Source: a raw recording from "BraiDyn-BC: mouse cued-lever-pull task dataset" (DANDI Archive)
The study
Wide-field calcium imaging of mouse dorsal cortex was combined with behavioural measurements over 15 training sessions. Water-restricted, head-fixed mice learned to pull a lever with the right forelimb within 1 s of a tone and hold it for water.

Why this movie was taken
It is one of many recordings collected to relate cortex-wide activity to movement and learning; this excerpt was not chosen for its content. Awake female VG1-GC#122 (VGluT1-Cre::Ai162, 165 days), training day 8. GCaMP6s in excitatory neurons reports population calcium, not single cells, through the intact skull. Left panel: blue-excited fluorescence, fixed contrast. Right panel: blue minus violet dF/F, brighter = more active, black -6.5% to white +39.1%, relative to each pixel's 25th percentile in this clip; some blood-flow signal remains on vessels. Olfactory bulbs top, visual cortex bottom, left hemisphere left. The clip runs 0 to 59.4 s, 199 frames about 0.3 s apart, each averaging 9 raw frames, so faster events are blurred. A 0.2 s tone with a successful pull comes at 3.9 s and water at 4.0 s. Lever pulling is logged at 0.0 and 3.9-8.7 s, then in short bouts until 56.7 s; licks often accompany them. Spatial scale is not recorded.

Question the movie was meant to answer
Does cortical activity change around the tone, pulls, licks and water, and if so where and when?

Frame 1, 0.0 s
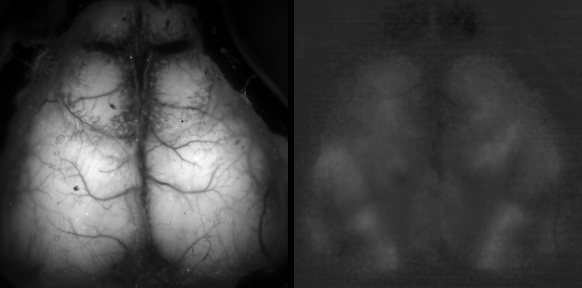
The dorsal cortex of an awake mouse is seen through intact skull, with frontal and motor areas behind the olfactory bulbs, somatosensory cortex further back and lateral, visual cortex at the rear, and the sagittal sinus separating the hemispheres. Excitatory neurons carry GCaMP6s: spiking lets calcium in through voltage-gated channels, calcium-bound sensor fluoresces more, and each pixel sums many cell bodies and much neuropil. The sensor decays over hundreds of milliseconds or more, so brief spiking leaves a lingering trace. In other work, right forelimb movement engages left motor and forelimb somatosensory cortex, while licking and general movement recruit both hemispheres. The tone, pull and water near 4 s will test how these circuits respond on day 8 of learning.

The cortex now sits in a low, patterned state: most areas are close to their own baseline, with modest elevations in both frontal regions, in lateral, probably whisker-related, somatosensory cortex, and in paired oblique bands of posterior cortex, probably medial visual or parietal areas. A central patch is stronger on the right. A pull is logged at this moment, yet left forelimb cortex does not stand out, so these patches could be ongoing activity, or the pull's early or residual trace; one frame cannot distinguish them.

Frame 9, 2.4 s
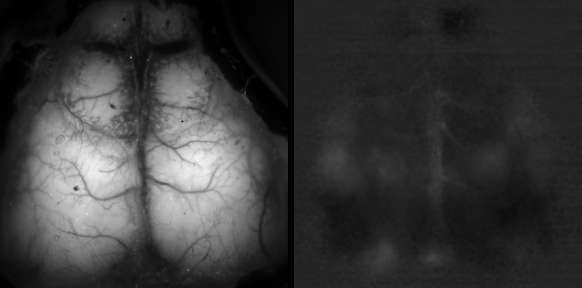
Limb and trunk somatosensory cortex activates in both hemispheres, then quiets before the tone. Paired central patches, probably hindlimb or trunk areas, strengthen by 0.3 s, are brightest around 0.9 s and have mostly faded by 2.4 s. The slow fall fits declining spiking plus GCaMP6s decay. The right patch, with its arm toward probable forelimb cortex, is stronger, so this is not simply the left-sided response expected for a right-forelimb pull. A postural or whole-body movement around the pull logged at 0.0 s could explain it, but spontaneous activity remains possible. The central patch in the first frame now looks like the start of this event.

The frontal and oblique posterior elevations fade by 0.9 s, and frontal cortex dips below its reference level near 1.5 s before partly recovering. Modest activity remains in left lateral somatosensory and posterior medial cortex. The sagittal sinus and its tributaries stand out from 2.1 s; this vessel-shaped signal is probably uncorrected blood flow, not neuronal calcium.

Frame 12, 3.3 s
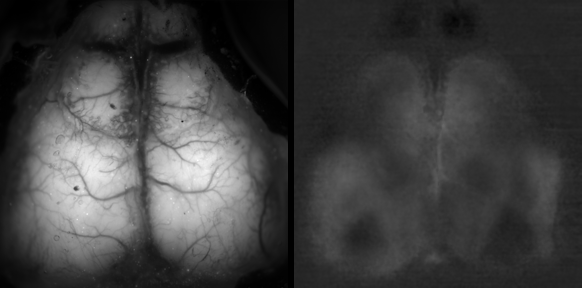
Excitatory neurons across almost the whole dorsal cortex fire together in one brief burst, with no tone or water yet and no pull or lick logged. Mean calcium jumps from baseline to about 20% in both hemispheres within one frame, by 2.7 s, then falls at 3.0 s and is mostly gone by 3.3 s. Lateral somatosensory cortex, especially on the left, and the posterior rim respond most; a patch in each probable visual cortex and the midline posterior cortex respond less. The olfactory bulbs stay dark and the areas differ, which argues against a lamp flicker. The abrupt rise is also faster than blood flow usually changes.

The fast fall fits brief spiking followed by sensor decay. The load sensor reads only 0.2 of its session mean between 2 and 4 s, the lowest value in the clip, so a vigorous body movement is unlikely; whisking or a silent arousal could still recruit both hemispheres. So could an interictal-like discharge: such large, brief, widespread events were recorded in several other GCaMP6 lines (PMC5604087). The pre-tone quiet noted earlier was therefore short-lived, and the residual medial frontal and lateral calcium must not be read as a tone response.

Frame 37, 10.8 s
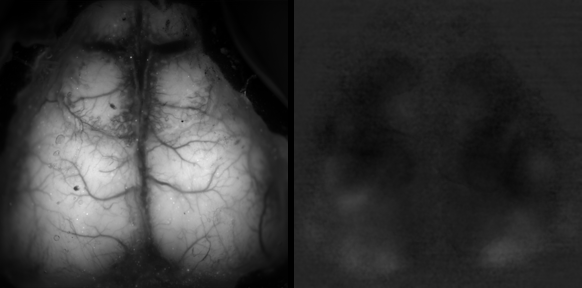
Cortex passes from a post-burst dip into the tone, then limb and trunk somatosensory cortex stays engaged in both hemispheres throughout the long pull. Limb and anterolateral areas sink below reference at 3.6 s. At 3.9 s, in the frame spanning tone and water, medial frontal, midline (probably retrosplenial) and posterior cortex, more on the right, rise to about 6-11% while anterolateral cortex stays low. This could be a tone response or a rebound from the burst; one trial cannot tell. Limb patches follow, near 8% by 4.5 s, as lateral, probably whisker-related, cortex dips.

The right patch, reaching toward probable forelimb cortex, climbs to 22% near 6.9 s while the left stays near 8%. Sustained calcium implies continued spiking, but the right bias is opposite to that expected for a right-limb pull; left-limb bracing or posture could contribute.

From 7.8 s lateral and frontal cortex join and the left catches up, peaking at 8.4-8.7 s as pulling and licking end. This broad activity fades far more slowly than the pre-tone burst, and body movement is at its highest of the clip, fitting a movement or arousal drive. The olfactory bulbs also brighten, perhaps with sniffing. By 10.8 s sensorimotor cortex falls below reference, leaving modest posterior, probably visual, activity.

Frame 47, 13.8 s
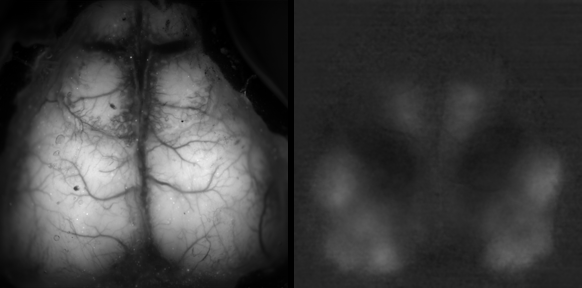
Cortex moves from a lateral and visual pattern into a limb pattern around a short pull. By 11.1-11.4 s left lateral, probably whisker-related, somatosensory cortex activates most, with medial frontal and posterior visual areas; licks are logged from 11.4 s and a pull at 11.6-11.7 s. By 11.7 s activity spreads through frontal and sensorimotor cortex. As the lateral signal fades, limb and trunk somatosensory cortex on both sides stands out around 12.0-12.3 s, about 0.4-0.7 s after the pull began and only slightly stronger on the right. The whole wave is nearly gone by 12.9-13.2 s. Whisking or lick preparation could explain the lateral lead, and the pull and its sensory feedback the limb phase.

At 13.5 s medial frontal and lateral somatosensory cortex rise together on both sides, joined by visual cortex at 13.8 s, while limb and trunk cortex falls slightly below reference. No pull or lick is logged then. In other work, long-range corticocortical and thalamic connections coordinate such distant areas, so this could reflect a shared network state. The dip could be reduced spiking or residual haemodynamics. The sinus signal at 11.4-11.7 s accompanies the licks and pull and is probably vascular, not neuronal firing.

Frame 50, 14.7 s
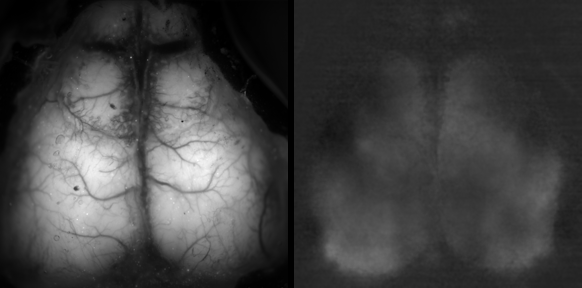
Excitatory neurons across nearly the whole dorsal cortex fire in a second brief, synchronous burst. Mean calcium jumps from 2% to 23% in both hemispheres by 14.1 s, has halved by 14.4 s and is mostly gone by 14.7 s, matching the time course of the pre-tone burst. The posterolateral rim, lateral somatosensory and medial frontal cortex respond most. Probable visual cortex, among the weaker areas in the first burst, is now among the strongest, especially at the left posterior corner, while anterolateral and limb cortex rise less.

The strongest areas largely match those already raised at 13.8 s, so that pattern may have been the burst's leading edge rather than a separate network state. A lick at 14.4 s and a pull at 14.4-14.8 s are logged only as the burst is already falling. The burst may therefore help trigger a movement, or both may follow a common preparation or arousal; sensory feedback from the pull cannot have started it. The large, short, bilateral rise still suits an interictal-like discharge, though its changed footprint is less expected of one stereotyped source. By 14.7 s anterolateral cortex starts to dip, through reduced spiking or haemodynamics, while modest calcium remains centrally and posteriorly.

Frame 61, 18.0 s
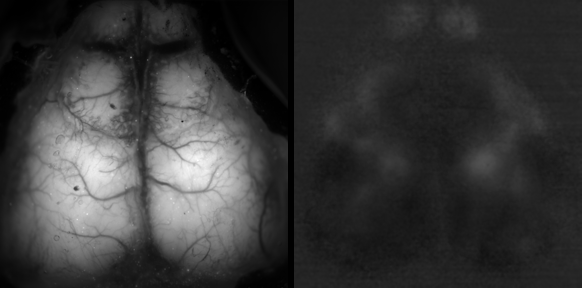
Excitatory neurons fall into a deep, widespread quiet state, then frontal and lateral somatosensory cortex fire in a region-limited burst. Anterolateral cortex dips by 15.3 s, and by 15.9 s nearly the whole dorsal cortex is about 5-6% below reference. This loss crosses area borders and partly reverses within 0.3 s, so reduced spiking, like a brief cortical down state, probably contributes; blood volume rising after the 14.1 s burst and the pull could deepen it.

Medial frontal cortex recovers first, on both sides by 16.2 s. At 16.8 s frontal and lateral, probably whisker-related, cortex jump to 27-38%, the lateral signal strongest on the left, while paired limb and trunk patches and much of posterior cortex are spared. A pull at 16.7-17.3 s and licks from 17.0 s are logged, but the frontal lead precedes them by about half a second, so it may reflect preparation or an internal rebound. The jump and half-width of about 0.6 s match the two earlier bursts, so this is probably a third, more selective one.

By 17.4 s calcium has dropped sharply, and by 18.0 s the spared limb patches are modestly active, stronger on the right, 1.3 s after pull onset. This repeats the order around the pull at 11.6 s. The sinus signal at 17.1-17.4 s is probably vascular.

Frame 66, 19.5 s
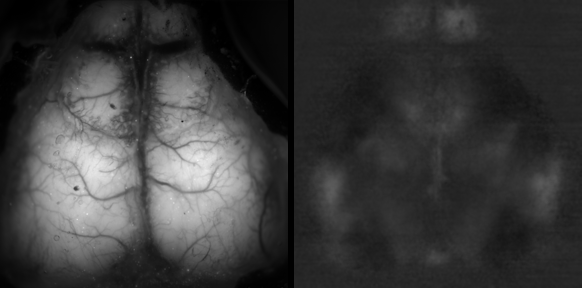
Excitatory neurons across nearly the whole dorsal cortex fire in a fourth synchronous burst. Calcium is already high in both hemispheres at 18.3 s, peaks at 18.6 s, when raw fluorescence also brightens, and is mostly gone by 19.5 s, a little longer than the earlier bursts. A pull is logged from 18.5 to 20.1 s, so firing begins with or just before it, while the first licks come at 19.5 s. Lateral somatosensory cortex and the posterior rim again respond most, now more on the right, and probable visual patches and left anterolateral cortex least. The limb and trunk patches, the most active cortex at 18.0 s, reach only about the cortex-wide mean, so the burst does not simply grow from them.

Paired medial frontal and lateral, probably whisker-related, areas stay raised through 19.2 s, perhaps because their neurons keep firing after the rest stop. Anterolateral cortex then dips, as after the second burst. An interictal-like discharge that jerks the limb, or a synchronous volley preceding a voluntary pull, would both give this order. Because no frontal-lateral rise is visible at 18.0 s, the pattern at 13.8 s was not a necessary leading edge. The faint sinus signal at 19.5 s is probably vascular.

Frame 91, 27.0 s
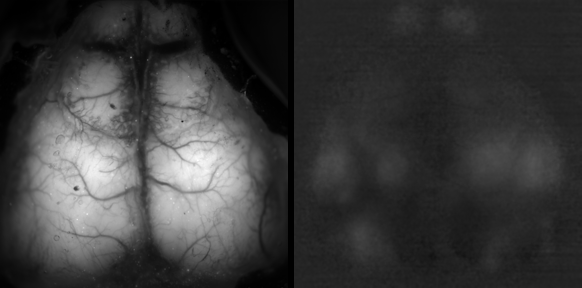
Sensorimotor cortex returns to a slower cycle tied to pulling, with no near-global burst anywhere in this interval. Late in the pull logged at 18.5-20.1 s, left limb and anterolateral, probably forelimb or mouth, cortex becomes clearly more active than the right, peaking at 20.1-20.4 s. This is the left-sided pattern expected for a right-forelimb pull, though the licks at 19.5-19.8 s could contribute. It fades by 21.0 s.

By 21.6-21.9 s medial frontal and lateral, probably whisker-related, areas are raised and the limb patches sink below reference. A pull at 22.5-22.8 s is then followed by limb activity on both sides, strongest at 22.8-23.4 s. At 24.6 s a right-biased wave, with no pull logged, involves medial posterior cortex and surrounds a spared limb patch. After the next pull, at 25.7-26.4 s with licks, anterolateral and limb cortex rise again by 26.1-26.4 s. The repetition suggests that movement and its feedback drive the limb phase, and that the preceding dip and frontal rise belong to preparation or an intervening state. By 27.0 s limb and lateral areas are modestly active together, so the alternation is not strict. Probable visual activity shifts from right to left. The branching sinus signal appears at both pulls and is probably vascular.

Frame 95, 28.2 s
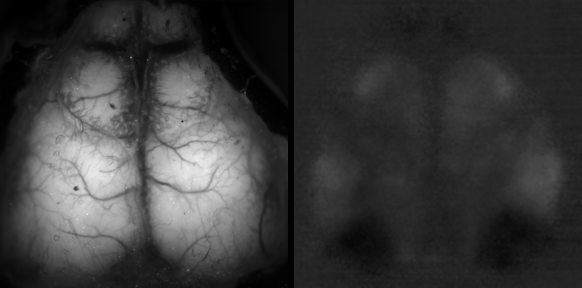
Excitatory neurons across most of the dorsal cortex fire in a fifth brief, synchronous burst, modestly biased to the right. Mean calcium surges to 21% at 27.6 s, when raw fluorescence also brightens, has halved by 27.9 s and is nearly gone by 28.2 s. Right lateral, probably whisker-related, somatosensory cortex and right frontal cortex respond most. Both had begun to rise at 27.3 s while limb cortex changed little, so this burst may have a focal lead there. Earlier bursts did not share one side: the first favoured the left slightly, the third strongly, and the second and fourth the right slightly, so they need not have one fixed origin.

A single brief lever movement is logged at 27.6 s, in the same frame, with no lick, tone or water. It could be a twitch set off by an interictal-like discharge, or a small voluntary pull whose preparation recruits the cortex; the timing cannot say which comes first.

Paired posterior, probably visual, patches are largely spared, and by 28.2 s fall well below reference. Interictal-like events in other GCaMP6 lines also often fail to reach visual cortex (PMC5604087). The localized loss suggests reduced firing, perhaps through inhibition, although haemodynamics could contribute. Weak frontal and lateral calcium remains.

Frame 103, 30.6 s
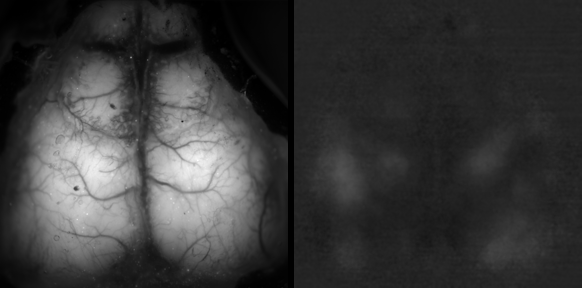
Sensorimotor neurons quiet deeply after the fifth burst, while the visual areas that were lowest at 28.2 s rebound to become the most active cortex. At 28.5 s most of the dorsal cortex is below reference, especially anterolateral and limb areas, resembling the anterolateral dips after earlier bursts. By 28.8 s these are lower still, yet both probable visual areas are already raised, and medial frontal cortex follows at 29.1 s. Body movement is low between 28 and 30 s, so locomotor-like arousal is an unlikely drive.

By 29.4 s medial frontal, visual and midline, probably retrosplenial, cortex are active together around sharply spared limb patches. Such local opposition suggests reduced limb-area spiking, beyond a global blood-volume change, although haemodynamics may deepen it. The visual signal persists to 30.0 s, longer than the bursts, so firing probably continues. A pull starts at 29.4 s, with licks at 29.5-29.8 s, after the visual and frontal rise has begun; the bright sinus at 29.7 s is probably a vascular accompaniment.

Limb and left lateral cortex then climb to their height at 30.0-30.3 s, 0.6-0.9 s into the pull, and fade by 30.6 s although pulling continues. This matches the limb phases after earlier pulls, so movement and its feedback probably drive it.

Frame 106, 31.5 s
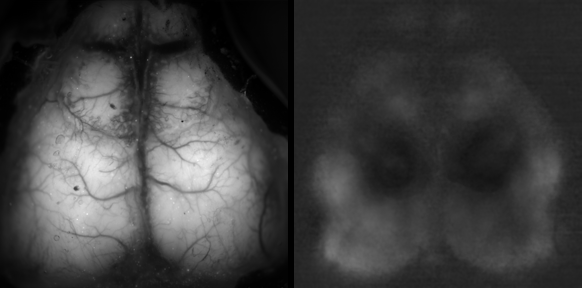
Excitatory neurons across frontal, lateral and posterior cortex fire in a sixth synchronous burst, but limb and trunk somatosensory cortex sits it out on both sides. Calcium is near baseline in most areas at 30.6 s, jumps by 30.9 s, has lost only about a quarter of its mean at 31.2 s and is mostly gone by 31.5 s. Left posterior cortex and both lateral, probably whisker-related, areas respond most, and the left hemisphere slightly exceeds the right. Visual cortex, largely spared in the fifth burst, now joins strongly, so each burst recruits a different set of areas.

The burst falls near the end of the pull logged at 29.4-31.1 s, with no lick nearby. The limb patches, active earlier in that pull and weakly so at 30.6 s, stay near reference at the peak and fall below it by 31.5 s. Local inhibition could silence them, while haemodynamics may deepen the late dip. Recent firing alone does not explain the sparing, because left lateral cortex was also active beforehand yet joined. A burst that bypasses limb cortex is unlikely to be driven by feedback from the pulling limb; interictal-like activity, whisking or arousal remain possible.

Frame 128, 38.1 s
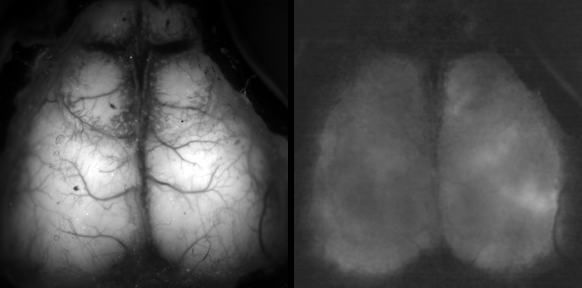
Excitatory neurons swing between deep quiet and strong sensorimotor activation linked to pulling, then fire together across nearly the whole dorsal cortex. Limb and anterolateral areas are about 6% below reference at 32.1-32.4 s, as a pull begins. From 33.0 s limb, forelimb and frontal areas become highly active on both sides, 17-18% at 33.3-33.6 s, while posterior cortex stays weak. Pulling is logged at 32.2-34.7 s and licking at 33.0-33.7 s, so this slow, regional wave is probably movement-related, and the bright sinus accompanying it vascular. It fades by 35.4 s with some olfactory bulb signal.

At 35.7-36.0 s medial frontal and lateral, probably whisker-related, cortex take over without a logged pull, and by 36.9 s limb cortex is again far below reference, probably from reduced firing plus increased blood volume. Frontal and lateral cortex fire again at 37.2 s, as a new pull starts at 37.2-37.9 s, and limb cortex recovers on both sides by 37.5-37.8 s, as after earlier pulls.

At 38.1 s both hemispheres are raised, most in right posterolateral cortex, as lever pulling ends but licking continues. This is probably a seventh burst on its rise. Limb cortex had already recovered and joins it, strongest on the right.

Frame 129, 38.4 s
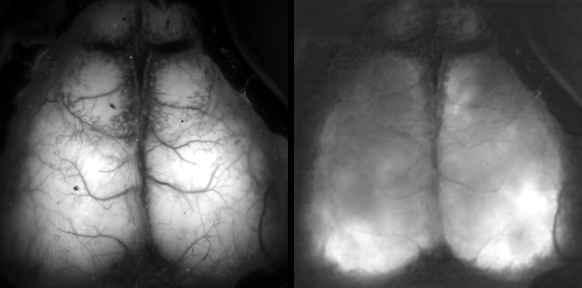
Excitatory neurons now fire together across nearly the whole dorsal cortex, so 38.1 s caught the seventh burst on its rise rather than at its height. The right posterolateral band, probably at the border of whisker-related and visual or association cortex, was already strongest then. By 38.4 s it reaches the top of the measured range, both posterior, probably visual, regions are nearly as active and raw fluorescence also brightens. This suggests a focal lead on the right, as in the fifth burst but further back.

Both posterior regions climb from about 11% to over 30% in 0.3 s, fast enough for callosal spread or a shared subcortical drive; this sampling cannot tell them apart. Left anterolateral cortex rises least, and a patch within right posterior cortex stays lower than its surroundings, perhaps through local inhibition. Vessels stay dark against the brightened tissue, supporting a neuronal rather than blood-flow source. Licking is logged throughout this moment and body movement is above average between 38 and 40 s, so an interictal-like discharge is not the only candidate: movement, arousal or a visual event could take part.

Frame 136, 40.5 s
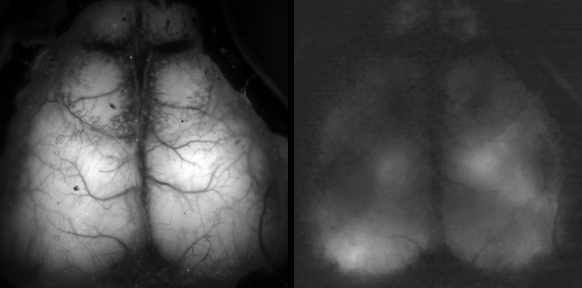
The seventh burst stays in posterior cortex while frontal and lateral cortex quiet. At 38.7 s the right posterolateral and both probable visual regions brighten slightly further, and they remain intense at 39.0 s, when left anterolateral cortex has already fallen to about 3%. This outlasts the earlier bursts several-fold, so neurons there probably keep firing rather than discharging once, making a single interictal-like spike a poorer fit.

The less active patch in right posterior cortex is still visible at 39.0 s and fills in by 39.3 s, so it was delayed rather than excluded. A matching patch on the left, dimmer than its surround at 38.7 s, becomes the brightest cortex by 39.3-39.6 s. Surrounding areas may recruit probable primary visual cortex late, perhaps after initial inhibition.

A pull is logged at 39.1-39.7 s. Frontal and lateral activity is modestly raised again from 39.3 s, with a bright, probably vascular, sinus signal. As these fade, limb and trunk patches stand out from 39.9 s, stronger and more laterally extended on the right, with the delay seen after other pulls. At 40.5 s they and left visual cortex outlast the rest. The right bias again does not match a right limb acting alone; posture or left-limb bracing could sustain it.

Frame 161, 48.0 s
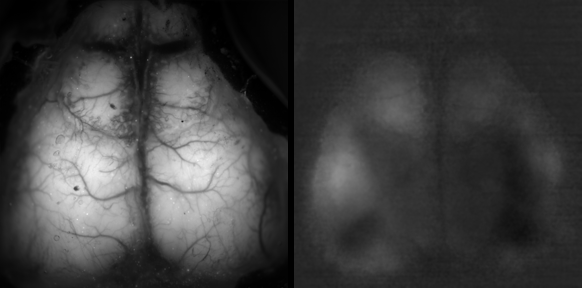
Excitatory neurons keep cycling between regional activity and quiet, with no near-global burst in this interval. The limb phase ends by 41.4 s. At 42.0 s medial frontal, left lateral, probably whisker-related, and midline, probably retrosplenial, cortex jump together to about 10-20% while limb cortex stays near or below reference, a second before any pull; they fade by 42.6 s. Limb areas are then depressed on both sides, more on the left, through reduced firing and perhaps blood volume.

A pull with licks at 43.0-43.5 s is followed by strong bilateral recovery of limb, forelimb and anterolateral cortex, 12-13% at 43.5-43.8 s and fading by 44.4 s, when the olfactory bulbs brighten. The timing and bilateral form repeat those of earlier pulls; the sinus signal at 43.2 s is probably vascular.

At 45.6 s probable visual cortex activates almost alone, 19% on the left and 13% on the right, about 0.4 s before the next licks and pull. Such confined recruitment suits visual input or local activity better than general arousal. The pull at 46.1-46.4 s brings weaker limb and anterolateral activity at 46.5-46.8 s. By 48.0 s left medial frontal and whisker-related cortex dominate without a logged pull, while the visual hotspots lie below reference, perhaps through inhibition or delayed haemodynamics.

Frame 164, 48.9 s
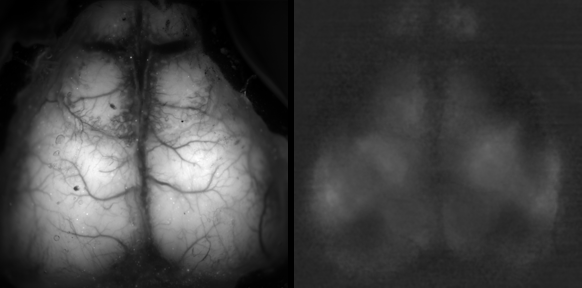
Excitatory neurons across frontal, lateral and limb cortex fire in an eighth synchronous burst, strongly biased to the left, but the posterior, probably visual, patches stay out. Left medial frontal and left lateral, probably whisker-related, cortex were already raised at 48.0 s and respond most at 48.3 s, so that pattern now looks like the burst's leading edge, as at 13.8 s. In other work, whisker sensory and motor areas excite each other through reciprocal connections, which could let them lead together. Calcium falls substantially by 48.6 s and is mostly gone by 48.9 s.

A single brief lever movement is logged at 48.3 s, without licking, as in the burst at 27.6 s. The leading edge comes before it, so feedback from the lever cannot have started the burst; a discharge that twitches the limb, or a volley preparing a pull, could explain both. Body movement is low between 48 and 50 s.

The centres of the visual patches stay near reference throughout. Because neighbouring cortex surges around them, local inhibition or missing drive is a likelier cause than haemodynamics alone. At 48.9 s limb patches on both sides outlast the burst beside weak lateral activity, 0.6 s after the lever movement. Anterolateral cortex starts to dip and the olfactory bulbs rise slightly, perhaps with sniffing.

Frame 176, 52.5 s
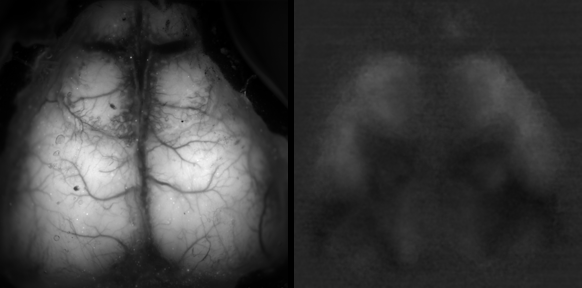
Excitatory neurons pass through a two-step post-burst quiet, separated by a weak pull-related response, then frontal and lateral cortex rebound on both sides. Anterolateral cortex dips by 49.2-49.5 s. A pull with licks is logged at 49.5-49.9 s; the sinus brightens with it, probably through blood flow, and limb and adjoining somatosensory areas are weakly active on both sides at 50.1-50.7 s, while the olfactory bulbs brighten, perhaps with sniffing. By 51.3 s lateral and limb sensorimotor cortex falls well below reference, with no new near-global burst before it, so such dips do not need one.

Probable visual cortex, spared in the eighth burst, is modestly raised by 50.4 s and remains so on the left at 51.9 s, so its silence was temporary.

Frontal-pole cortex starts recovering at 51.6-51.9 s while lateral cortex is still low. By 52.5 s frontal and anterolateral areas are active around depressed limb patches, and visual activity has faded. Lateral cortex reverses within 0.6 s, which suggests resumed firing more than slow blood-volume recovery. This repeats the frontal lead and limb sparing near 16-17 s. No pull or lick is logged between 50 and 53 s, so an internal rebound, preparation or whisking is a better candidate than pulling or licking.

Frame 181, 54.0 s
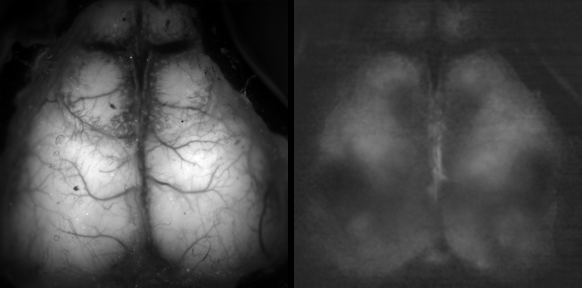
Excitatory neurons across frontal, lateral and midline cortex fire in a ninth synchronous burst, this one dominated by frontal, probably motor, cortex on both sides. Mean calcium jumps from 1% to 19% by 52.8 s, is still 15% at 53.1 s and falls to about 10% by 53.4 s, a slower decay than in most earlier bursts, so frontal firing was probably prolonged. The frontal and lateral areas raised at 52.5 s respond most, so that rebound probably led into this burst, as at 48.0 s. Limb patches rise less, and paired posterior, probably visual, areas again stay out, with sharp edges that suggest local inhibition or missing excitatory drive.

The burst starts about 0.6 s before licks at 53.4 s and a pull at 53.5-54.0 s, so it could be preparation for them, or an interictal-like discharge that happens to precede them. From 53.4 s limb and probable forelimb cortex outlasts the rest on both sides, about 18% on the right against 11% on the left, while medial frontal cortex sinks. This coincides with the pull, which probably sustains it, as after other pulls. By 54.0 s lateral, probably whisker-related, cortex is near or below reference and posterior cortex is weakly raised. The bright sinus at 53.4-54.0 s is probably vascular.

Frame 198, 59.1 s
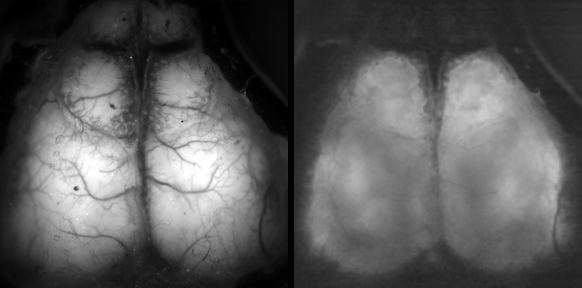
Excitatory neurons across nearly the whole dorsal cortex fire together in a tenth burst, about 2 s after the last logged lever pull and with no lick. Like the first burst, it therefore does not need a pull, and body movement is again low; whisking or arousal could still drive it, so interictal-like activity remains possible. It builds over two frames: at 58.8 s right frontal, lateral and posterior areas are already raised, more on the right, and by 59.1 s frontal and lateral, probably whisker-related, cortex respond most, while limb areas and probable visual cortex rise less. Frontal cortex was among the quieter areas at 58.2-58.5 s, when posterior cortex was active, so the burst does not simply grow from the most active region.

Beforehand, most of the cortex is quiet at 54.9 s and limb and anterolateral areas lie well below reference at 55.5 s. A pull with licks at 55.8-56.7 s brings limb and probable forelimb cortex up on both sides from 56.1 s, peaking at 57.0 s with the right stronger, as body movement rises. Posterior, probably visual, cortex then activates on both sides at 57.6 s. The right limb patch lingers at 58.2 s, longer than bursts take to fade, so posture or left-limb bracing may contribute.

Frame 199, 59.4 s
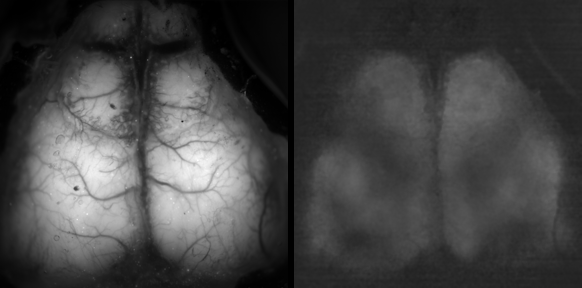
Excitatory neurons stop firing together almost at once, ending the tenth burst. Calcium loses about two thirds of its rise within 0.3 s in both hemispheres, as fast as in the briefest earlier bursts and unlike the slower ninth. Medial frontal, lateral, probably whisker-related, and midline posterior, probably retrosplenial, cortex keep a modest signal, whereas limb areas and the paired probable visual patches are back near reference. These areas had risen less, so simple sensor decay could leave this pattern without any active inhibition. The clip ends before a post-burst dip could appear.

Across the clip, limb and forelimb cortex becomes active on both sides within about a second of pulls, after the tone and in the later short bouts alike, so this is a repeatable movement-related response that does not isolate right-forelimb control. The largest events are the brief bilateral bursts, recurring irregularly without tone or water. Several start with or just before a lever movement, but the first and last have none, and they do not coincide with high body movement. Interictal-like discharge remains possible, as does preparation, whisking or arousal; electrical recording and face video would be needed to decide.

